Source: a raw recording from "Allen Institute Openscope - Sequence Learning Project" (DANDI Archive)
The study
Head-fixed mice on a running wheel passively watch three 2 s greyscale natural movie clips (A, B, C) while two-photon microscopy images visual cortical areas. The collection was made to ask whether cortical neurons come to predict a learned sequence, and whether this is common to several areas.

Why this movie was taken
It samples the random-order block (clips and grey screen) after 500 A-B-C repeats in mouse 690567's first recorded training session, 64 min in. Awake male, 141 days, Cux2-CreERT2;Camk2a-tTA;Ai93: GCaMP6f in upper-layer excitatory neurons, brighter when a cell fires. V1, 267 µm deep, single plane. Left: fluorescence, fixed contrast. Right: dF/F against each pixel's median in this clip, 0 (black) to +35% (white); steady brightness cancels, and flickering speckle is noise. 142 frames, 0-59.32 s, about 0.42 s each (4 raw frames averaged); 1.21 µm pixels; motion-corrected, cropped, smoothed. Onsets (s): A 6.7, 18.8, 28.8, 36.8, 38.8, 50.8; B -1.3, 2.7, 16.8, 24.8, 30.8, 42.8, 48.8, 54.8; C 10.8, 12.8, 22.8, 44.8, 46.8, 58.8; grey at the remaining 2 s steps from 0.7. Mean running speed is 4-44 cm/s until 30 s, then 0.

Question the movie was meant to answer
Which cells, if any, change brightness, when, and does this relate to clip, grey screen or running?

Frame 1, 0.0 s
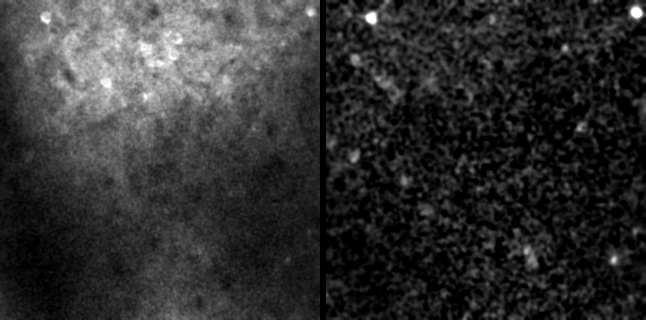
Excitatory neurons in upper-layer mouse V1 are being watched here, about 267 µm down, as the animal runs and views natural movies. Each spike lets calcium into the cell, GCaMP6f binds it and brightens, and the signal outlasts the spikes by several hundred milliseconds, so one 0.42 s frame reports recent firing rather than single spikes. V1 neurons are known from other work to fire sparsely, each driven by particular features in its receptive field, with running often raising their gain. The random order tests whether responses follow the current clip or retain an effect of the trained A-B-C sequence.

Clip B has been on for 1.3 s, and only a few cells are strongly active: two compact somata, near the upper left and upper right corners, reach the top of the dF/F scale, and a handful of others are weakly raised. Most of the population is at or near baseline. The ring-shaped cells in the brighter upper tissue show cytoplasmic indicator excluded from nuclei, but most barely register in dF/F, so their steady brightness probably reflects expression or resting calcium. The diffuse glow between them is largely neuropil. A single frame cannot separate a B response from running-related or spontaneous firing.

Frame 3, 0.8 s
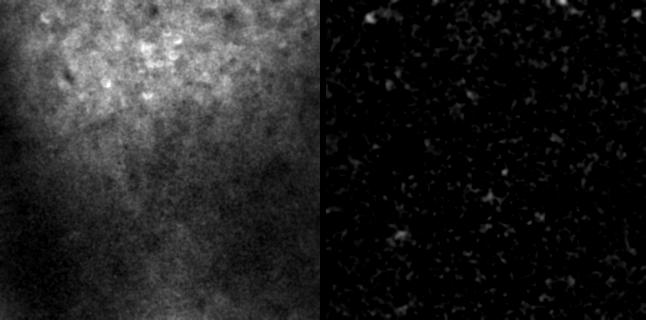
The two strongly active neurons stop firing at their earlier rate, and their calcium signals fall. Both are still bright at 0.4 s, the upper-right one already less so, and only weakly raised at 0.8 s; the upper-left soma now looks like a dim ring again. Calcium extrusion and unbinding from GCaMP6f probably set this decay. A close neighbour of the upper-left cell and two somata below brighten at 0.4 s, then mostly fade, so different cells take brief turns rather than the population firing together.

The diffuse dF/F also drops across the field, starting by 0.4 s and continuing after grey replaces clip B at 0.7 s. The 0.4 s frame falls mostly within B but may average in the first moments of grey, so the decline begins with B's last fraction of a second or at its offset. Lower neuropil activity could explain it, as could a small axial shift in the running mouse. One cell at the top edge is bright at 0.8 s, too late to assign to B or grey from a single frame.

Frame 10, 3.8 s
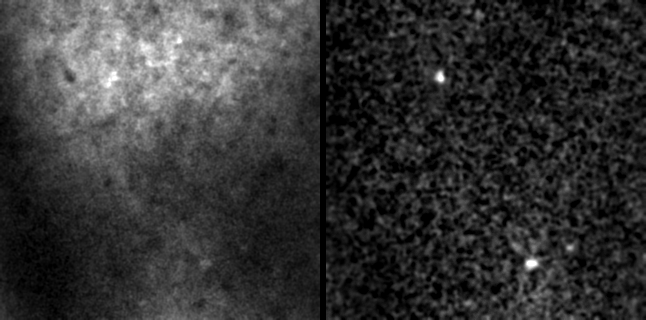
Upper-layer V1 passes from its quietest point, under grey, to a broader rise in calcium as B returns at 2.7 s. Diffuse dF/F bottoms out around 1.3-1.7 s, edges up by 2.5 s and climbs mainly at 3.4-3.8 s. Visual drive to neuropil probably contributes, but the early rise, blurred by averaging, also leaves room for running, arousal or a focal shift.

Single neurons still take brief turns. Two neighbours toward the lower right brighten during grey at 1.7 s: the lower one is bright at 2.5 s and mostly gone by 2.9 s, when the upper one peaks before fading. B cannot have started these transients. A third cell is raised at 3.4 s, and a separate soma just below it is bright at 3.8 s, along with an upper-tissue soma faintly raised a frame earlier. These last cells are B-response candidates. The two corner cells bright 1.3 s into the previous B are not active at 1.1 s into this one, so they have not yet repeated.

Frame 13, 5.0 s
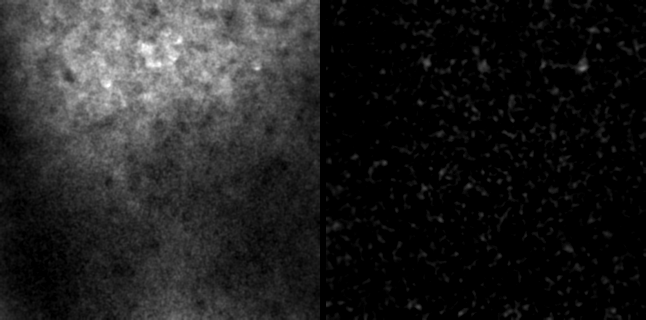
Upper-layer V1 reaches the peak of its diffuse calcium rise late in B and then drops close to its earlier low as the clip gives way to grey at 4.7 s. Neuropil dF/F is highest at 4.2 s, already falling at 4.6 s and lowest at 5.0 s, much as it fell around the first B-to-grey change. That repeat strengthens the case for clip-locked drive, perhaps a weaker final part of B, but running, arousal or a focal shift could also do this.

The B-response candidates are brief: the upper-tissue soma drops to a faint signal by 4.2 s, while the lower one fades over two frames. GCaMP6f clears within a few hundred milliseconds, so a burst that ends can lose most of its signal in one averaged frame. A few cells toward the sides are weakly raised only at 4.2 s. Neither corner cell repeats its strong signal at the matching phase of B. At 5.0 s three upper-tissue somata stand slightly above the darkened surround, too weakly to call grey responses.

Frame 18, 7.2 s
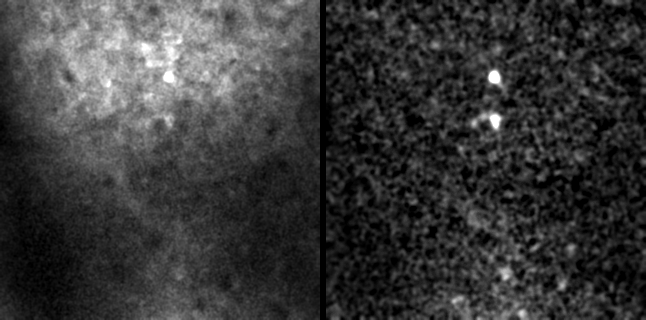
Upper-layer V1 switches from sparse firing under grey to a strong, field-wide response as clip A begins at 6.7 s. Diffuse dF/F stays low through most of grey, lifts slightly at 6.7 s and clearly by 7.2 s. This third change near a clip boundary strengthens the case for visual drive to neuropil, though running or a focal shift could still contribute. Two upper-tissue somata, one below the other, jump from baseline to the top of the scale within one frame, as expected of a brief burst soon after onset. They are candidate A responders; several lower somata rise more weakly.

Grey itself is not silent. Two of the three faint somata at 5.0 s become bright at 5.5 s, so those signals were real onsets; one fades by 5.9 s, the other by 6.3 s. They could be responses to B's offset or spontaneous. Toward the lower right, the same two neighbours that fired in the previous grey fire again in the same order, the lower one at 5.5 s and the upper one around 6.3-6.7 s. That is a first repeat of firing under grey, and the upper cell's signal again outlasts grey only as a decay.

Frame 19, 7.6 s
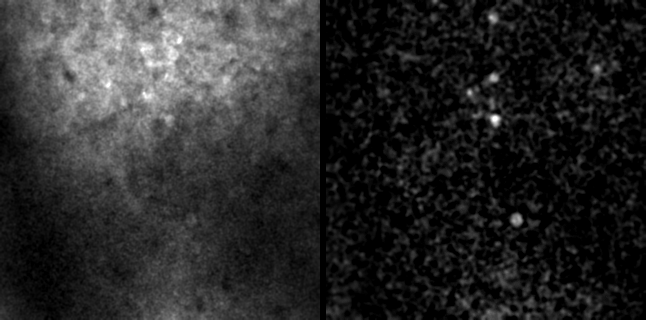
Upper-layer V1 lets most of its diffuse response to clip A collapse within about 0.9 s of onset, while activity passes to other single neurons. Field-mean fluorescence falls from about 6% above its median to under 2% by 7.6 s with A still playing, still above the grey-period low, whereas during B it climbed until late in the clip. The fall therefore needs no clip boundary. A brief onset response, or a change in A's content, could explain it, but so could running or a focal shift.

The two candidate A responders now diverge: the upper soma drops from the top of the scale to a modest signal, as if its burst has ended and calcium is clearing, while the lower stays bright, suggesting a larger peak or continued firing. The weakly raised lower somata fade. A small soma beside the upper responder, one near the top edge, one to the right and a round one below mid-field newly brighten; these are candidates for a later moment of A, pending repeats.

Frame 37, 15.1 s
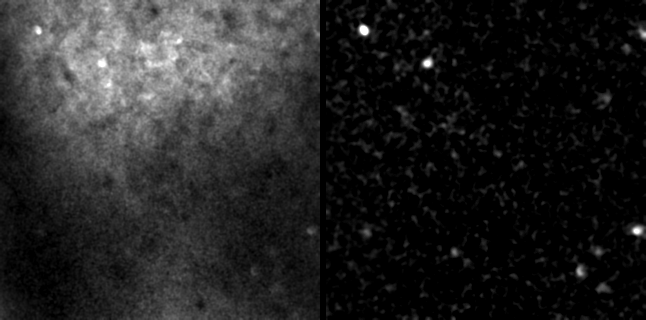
Upper-layer V1 again falls to a low under grey, but C drives it differently from A. Neuropil dF/F is low as A ends, minimal at 9.6 s and partly recovered by 10.5 s, before C starts. It rises broadly by 11.4 s, 0.6 s into C, and stays moderately high through both Cs, strongest again at 14.3-14.7 s, then falls by 15.1 s in grey. A sustained response to C, against A's brief one, fits visual drive by the clips' content, though running or focus remain possible.

Single neurons keep taking turns. Late A has an upper-left and a top-edge soma saturated at 8.4 s. Several right-side somata and one at the bottom edge fire late in the first C; the bottom-edge cell is saturated from 12.2 to 13.0 s.

Grey has its own cells. The lower member of the lower-right pair fires again at 9.7 s, its third grey in a row. An upper-right soma fires 0.9 s into grey and decays into C. Of the two upper-left somata bright at 15.1 s, one was already saturated late in C; the other lights up only in grey, as it did soon after B ended at 5.5 s, making it an offset-response candidate.

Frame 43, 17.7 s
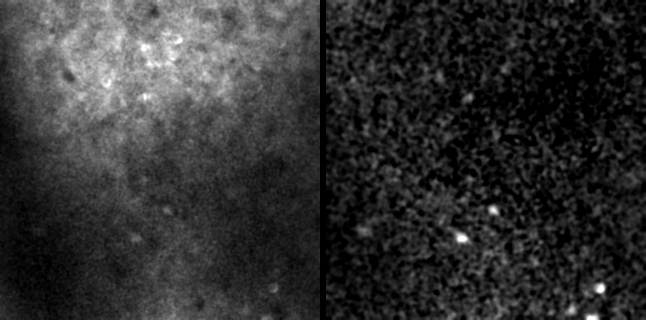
Upper-layer V1 again has one neuron firing strongly under grey, then regains diffuse activity once B starts at 16.8 s. The upper-left pair active at grey onset fades by 16.0 s, as their calcium clears. A soma below mid-field then jumps from baseline to the top of the scale 1.1 s into grey. Its fluorescence peaks at 16.4 s, more than doubling, and then falls by roughly a third to a half each frame through 17.7 s. That is one large burst, ended before B, whose calcium takes over a second to clear; B neither starts nor visibly prolongs it. It could be spontaneous, running-related or tied to time in grey.

Neuropil dF/F rises clearly by 17.2 s, another match with clip onset, but the upper right stays dark. Uneven visual drive or a focal shift could explain that patchiness. By 17.7 s a new lower soma, one toward the lower right and others at the bottom edge are bright: candidates for early B, pending repeats.

As one lower-right soma fades by 15.6 s, the lower cell of the earlier pair brightens beside it. That cell has now fired in four greys running, so it is a stronger grey-preferring candidate than its fading neighbour.

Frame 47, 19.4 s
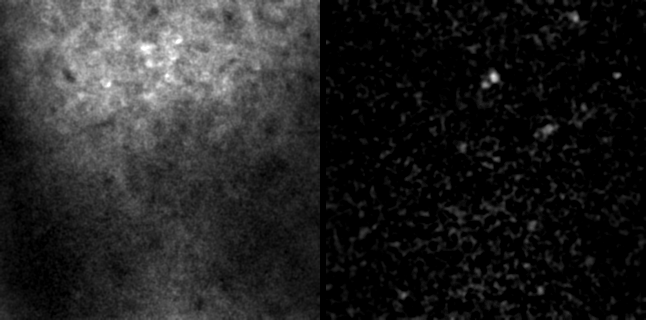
Upper-layer V1 lets its diffuse activity collapse late in B, and clip A does not revive it. Neuropil dF/F is still high at 18.1 s, falls by 18.5 s, before A starts at 18.8 s, and is very low 0.6 s into A. Diffuse signal has now dropped near the end of all three Bs, strengthening a link to B's content or response adaptation. The first A, which followed grey, produced a strong rise at this phase, so clip onset alone is not enough. Recent visual history, running or focus could account for the difference.

Single cells keep handing over. The early-B candidates are faded or gone by 18.5 s. Meanwhile an upper-tissue soma climbs from faint to saturated over 17.7-18.5 s, then decays by 19.4 s, consistent with a burst in late B. Two somata near the upper corners are bright 1.3 s into B, but they are not the pair seen at 0.0 s, so that pair has not repeated. The upper of the two A responders from 7.2 s does repeat: it is bright in the frame that starts around A's onset and brighter at 19.4 s, beside a dimmer neighbour. It responds early in A even though the neuropil does not, so somatic drive and neuropil signal can part company.

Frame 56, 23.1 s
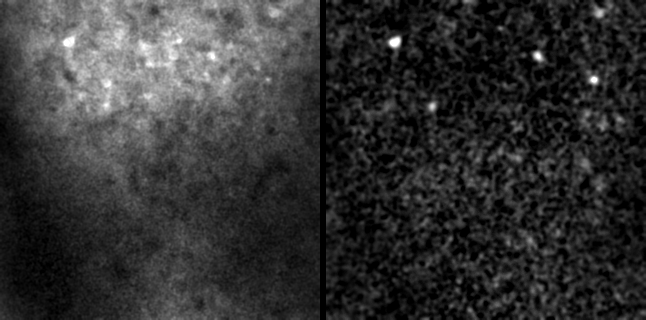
Upper-layer V1 stays in its low diffuse state through the rest of A, becomes quieter still under grey, then is re-engaged as C begins at 22.8 s. Neuropil dF/F is near its minimum by 21.9 s, lifts slightly at 22.7 s and is broadly raised by 23.1 s, most clearly through the middle and lower tissue. Another clip after grey thus brings a rise that A, directly after B, lacked. Recovery from adaptation during grey could explain this, though running or focus remain possible.

In late A, a mid-field soma rises from 19.8 to 20.2 s and falls to about a third by 20.6 s, a short burst whose calcium clears. The top-edge soma that saturated late in B also fires at 20.2 s, so it is tied to the late part of more than one clip. An upper-right soma is faint at 21.9 s, saturated at 22.7 s and decaying at 23.1 s; C did not start its transient. A compact neighbour farther right is bright at 22.7 s: the same cell that fired late in the grey before the first C, a second such burst, although this frame may straddle C's onset. By 23.1 s an upper-left soma is saturated, another below it bright and one near the top-right corner weaker; these are early-C candidates, pending repeats.

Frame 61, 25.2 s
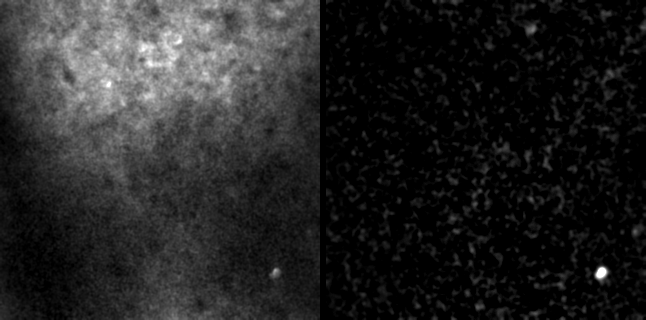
Upper-layer V1 lets its diffuse response to C decay while the clip still plays, and B, following directly at 24.8 s, has not revived it by 25.2 s. Neuropil dF/F falls through 24.0 s, recovers slightly at 24.4 s and is very low at 25.2 s, whereas B after grey brought a clear rise by this phase at 17.2 s. Like A after B, this fits adaptation that grey relieves, though running or focus could contribute.

The early-C candidates take staggered turns: the upper-left soma and the one below it fade first, while the top-right cell peaks at 23.6 s. The upper-right soma, nearly silent by then, saturates again at 24.0 s, so it probably fired a second burst. Two upper-tissue somata are active by 24.4 s, both candidates for late C. A lower-right soma, faintly raised at 24.4 s, is saturated by 24.8 s and still bright at 25.2 s. B therefore did not start its transient, though it could help sustain it.

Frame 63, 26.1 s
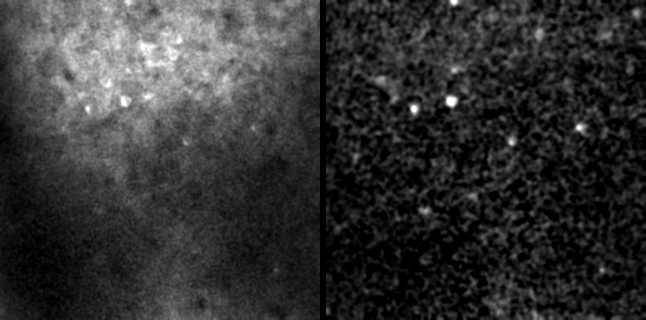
Upper-layer V1 does regain diffuse activity during B, but late: neuropil dF/F is very low 0.4 s into the clip, rises by 25.7 s and is higher again at 26.1 s, most evenly in the upper tissue. Grey is therefore not required for a rise. Because earlier Bs also climbed until late, B's own content may supply the drive, with adaptation after C perhaps only delaying it, so adaptation alone is not enough. Running or focus could still contribute.

Single neurons take over in sequence. The lower-right soma decays to a faint spot, so B did not visibly sustain its firing. A left-side soma jumps to saturation at 25.7 s and begins to decay as a neighbour toward mid-field saturates. That mid-field cell is the one that fired late in A at 20.2 s, so it is not private to B. A top-edge soma is bright in both frames. On the right, one cell fades and a separate cell just below brightens. These are mid-B candidates. The top-right corner cell from 0.0 s is weakly active again at 25.7-26.1 s, a partial repeat in B, while the upper-left one stays silent.

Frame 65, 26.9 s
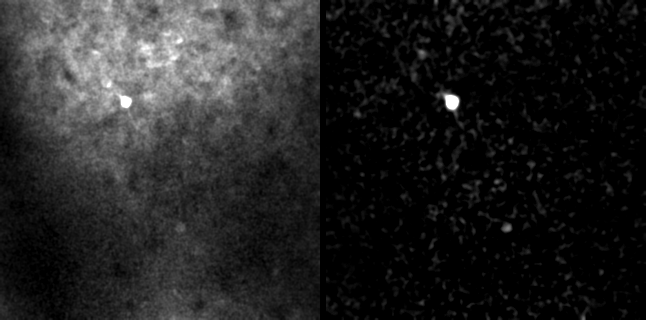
Upper-layer V1 loses its diffuse drive late in B once more, just as one neuron fires a second strong burst. Neuropil dF/F falls by 26.5 s, before grey at 26.7 s, and is very low at 26.9 s. All four Bs have now ended this way, after different preceding stimuli, which strengthens a link to B's own content, though running or focus remain possible.

The mid-field neighbour, saturated at 26.1 s, loses about half its signal by 26.5 s, then reappears in the same place at 26.9 s about 40% brighter than at 26.1 s, with a thin process, probably a dendrite, lit beside its soma. Halving in one frame is ordinary GCaMP6f clearing for cells here, so two bursts explain the dip simply. The second loads soma and process with more calcium. Grey had barely begun, so late B or spontaneous firing is likelier than an offset response.

The left-side soma fades. An upper-left soma peaks briefly at 26.5 s, and a lower soma appears then and persists weakly: late-B candidates. A mid-right soma bright at 26.5 s is gone by 26.9 s, a brief burst.

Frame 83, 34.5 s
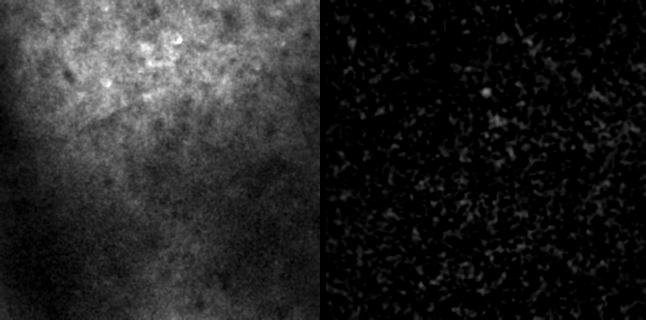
Upper-layer V1 answers A, after grey, with a brief rise and then responds to B even after the mouse stops running at 30 s. Neuropil dF/F rises at 29.0 s, 0.2 s into A, and has largely gone by 29.4 s, the same short course as the first A but about half the size. B brings a slower rise that peaks at 32.0 s, 1.2 s in, falls by 32.4 s and reaches a field-wide low under grey at 33.2 s. B's rise and fall therefore do not require running, and stillness makes running-related focus shifts less likely, though arousal could still contribute.

The mid-field neuron is nearly cleared by 28.2 s, saturates again in late A at 29.9-30.3 s, decays and saturates once more in B at 32.0-32.4 s. It fired late in A at 20.2 s and in B at 26.1 s, so it responds at repeatable moments of both clips rather than to B alone. The top-right corner cell is bright in B at 32.0 s, the same cell as at 0.0 and 26.1 s; the upper-left soma is a different one. An upper-tissue soma saturates as B ends, as it did weakly late in the third B.

One soma is saturated 0.6 s into A; under grey at 34.5 s a close neighbour is weakly active.

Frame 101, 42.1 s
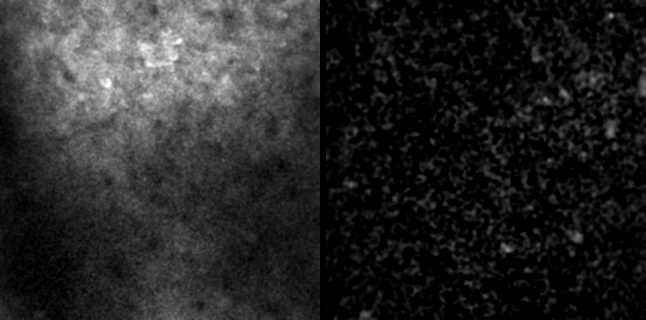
Upper-layer V1 responds modestly as A follows grey, then is almost silent when A repeats, although the mouse is not running. Neuropil dF/F lifts 0.2 s into the first A, mainly in lower tissue, but shows no such lift at the start of the second and reaches its low 0.8 s in. Another low after a preceding clip fits recent-history adaptation without requiring running. At 42.1 s neuropil is mildly raised 1.3 s into grey, so grey is not always the quietest state.

The upper A responder from 7.2 and 19.4 s fires again 0.2-0.3 s into both As. This repeat, at the same early moment after different preceding stimuli, makes it the best A-responsive cell so far. A bottom-edge soma also fires early in both, saturated at 37.0 and 39.1 s with silence between, but it saturated late in the first C too, so it is not private to A. The top-edge soma saturates near the end of both As, 1.5-1.6 s in, as it did late in the second A and late in Bs. A lower-right soma joins it in the first A.

An upper-right soma bright at 37.0 s began under grey at 35.8 s, so A did not start it; it is the cell that fired late in the greys before both earlier grey-to-C changes.

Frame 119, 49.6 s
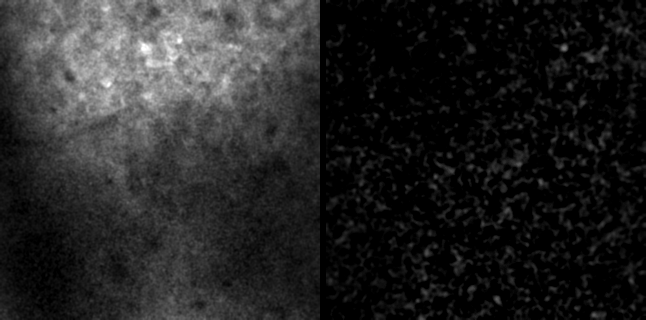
Upper-layer V1 gives its broadest response in this interval when B follows grey: neuropil dF/F is raised field-wide at 43.3 s and again at 44.2 s, but mostly falls by 44.6 s, before B ends. It is low midway through C, only slightly higher as C repeats, and very low early in the next B, still below its median 0.8 s in, when earlier Bs were already rising. With the mouse still, this fits recent-history adaptation without needing running, though arousal could contribute.

Single neurons fire against this background. The late-B soma from 18.5 s saturates again at 44.2-44.6 s at the same moment of B, and the mid-field neuron joins at 44.2 s. The top-right corner cell is only faint. The upper-right cell that fires late in grey does so again at 42.5 s and fades during B.

In C, an upper soma saturates 1.5 s into the first presentation and is bright 1.6 s into the second; a top-edge soma fires 1.1-1.2 s into each, probably the cell active at that moment of the first C. These are the better C-responsive cells. A separate upper-right soma bursts late in B, midway through C and through the middle of its repeat, with partial clearing between bursts, so it is not private to C. A right-side soma saturated in the first C does not reappear.

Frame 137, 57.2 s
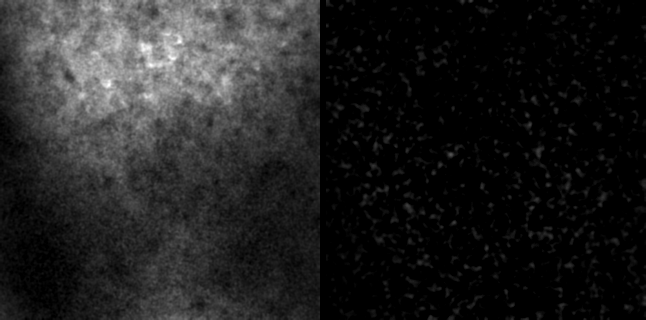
Upper-layer V1 stays quiet through the rest of B, A and into grey, then regains diffuse activity before B can have driven it. This B never develops the usual diffuse peak. In grey, neuropil dF/F is lowest 0.6 s in, but is raised by 53.9 s and higher at 54.7 s. Part of the rise after grey may therefore be recovery or spontaneous activity, not response to the clip. B still adds its own: the signal dips at 55.1 s, is high at 55.5-56.0 s and falls by 56.4 s with B still playing, reaching its low as grey begins. With the mouse still, running is not required, though arousal or focus remain possible.

Some cells keep their timing even so. The late-B soma saturates at 50.5 s despite the missing neuropil response, and is bright late in the next B at 56.4 s, its fourth B. Both A responders from 7.2 s reappear more weakly at 50.9-51.3 s, early in A. The mid-field neuron fires again 1.2 s into B.

A lower-right soma saturated at 54.7 s, around B's onset, is gone by 56.0 s. An upper-left soma saturates late in A and, in the same place, in B, so it is not selective for one clip. An upper-tissue soma saturates 0.7 s into B. The top-right corner cell stays silent in both Bs, so it repeats only in some.

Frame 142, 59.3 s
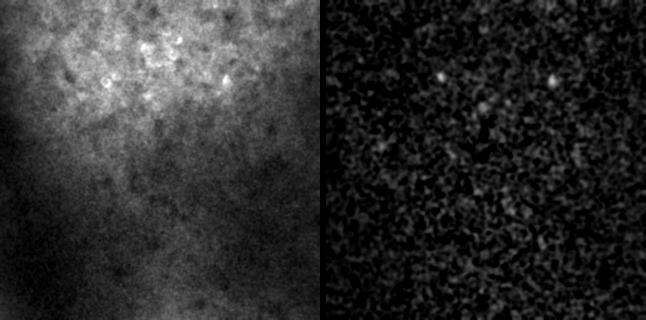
Upper-layer V1 becomes active again during grey, then gains a further modest rise as C starts at 58.8 s. Neuropil dF/F recovers from its 57.2 s low to a mild field-wide rise by 58.1 s, dips at 58.9 s and is slightly higher than before 0.5 s into C. With the mouse still, this supports recovery or spontaneous drive within grey, on which C's onset adds a small response.

Single neurons again fire in turn. An upper-right soma and a left-side pair brighten by 57.6 s; one of the pair fades early, while the other stays bright until 58.9 s, suggesting sustained or repeated firing. The upper-right soma is the one that fired at 5.5 s, also just after B gave way to grey, so it may respond to B's offset, though it missed other such transitions. A lower-right soma peaks at 58.5 s and decays. Grey offers no moving image, so these are spontaneous or delayed offset responses. Another upper-right soma is bright at 58.9-59.3 s; it saturated 0.6 s into an earlier C and fired weakly in B, so C may contribute. An upper-left soma and a weaker one nearer mid-field appear by 59.3 s, but the upper-left one also fired in earlier Bs, so it is not private to C.

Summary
Upper-layer V1 excitatory neurons fire sparsely and in turn. Each burst loads the soma with calcium, GCaMP6f brightens within a frame, and the signal usually clears within one to three frames. The largest rise is in a neuron below mid-field, whose fluorescence more than doubles under grey at 16.4 s and clears over more than a second. Many cells return to the same moment of a clip: an upper soma fires early in five of six As, another late in four of eight Bs.

Beneath this, diffuse neuropil calcium rises and falls across the field with a shape that depends on the clip. A after grey gives a rise that is over within a second (7.2, 29.0 s). B climbs to a peak roughly 0.5-1.5 s in and falls before it ends (4.6, 18.5, 26.5, 32.4, 56.4 s). C's response is more sustained while the mouse runs and weaker later. Grey is usually lowest about 0.5-1 s in, then recovers, sometimes strongly (54.7, 58.1 s). All this continues, at smaller size, after running stops.

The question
Many cells change brightness, mostly briefly, and activity does relate to the clips. Clip identity and time within it explain about 55% of the variance in field-mean fluorescence, against about 11% on average, and at most 30%, when the schedule is shifted in time. Of 78 repeatedly active sites, about 31 are timed to the schedule more than chance allows, where about 4 would be expected.

The clearest examples are the early-A soma (7.2, 19.4, 37.0, 39.1 and weakly 50.9 s), the late-B soma (18.5, 44.2, 50.5, 56.4 s) and a top-edge soma midway through C (11.8, 45.9, 48.0 s). Others respond at set moments of more than one clip: the mid-field neuron in late A (20.2, 30.3 s) and B (26.1, 32.0, 44.2, 56.0 s), a top-edge cell late in A and B, and a bottom-edge cell in A and C. A lower-right cell fires mainly under grey, in the first four greys and again at 27.8 s. An upper-right cell fires late in grey before a clip (9.7, 22.7, 35.8, 42.5 s). Running is unnecessary for activity. Diffuse swings and active cells are fewer or smaller once the mouse is still, but stillness comes only in the second half, so running cannot be separated from time or arousal. Sequence prediction cannot be judged.

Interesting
First, diffuse calcium falls before B ends, after different preceding stimuli; the B at 48.8 s, which never rose, is the exception. The same late fall in B and early transient in A appear in two other sessions of this mouse, while another mouse's V1 shows a different, longer course for A. This points to B's and A's content passing through the receptive fields imaged here. I am fairly confident in the pattern and less sure of its cause. Reversing B or masking parts of it would test this.

Second, A is weak in the neuropil directly after B (19.4, 51.3 s), and also in this mouse's other sessions, yet there A after C or after A is often strong. So a general adaptation to any preceding clip does not fit well; history specific to B, or B's own late low, is likelier. Yet the early-A soma still fires after B. Confidence is low to moderate. Varying the stimulus before identical As would test it.

Third, the mid-field neuron fires two bursts across B's end (26.1, 26.9 s), the second lighting a thin process, probably a dendrite. The dip between them matches its ordinary calcium clearing, so a focus shift is not needed. Confidence is moderate. Faster multi-plane imaging with a static structural marker would settle the process's identity.

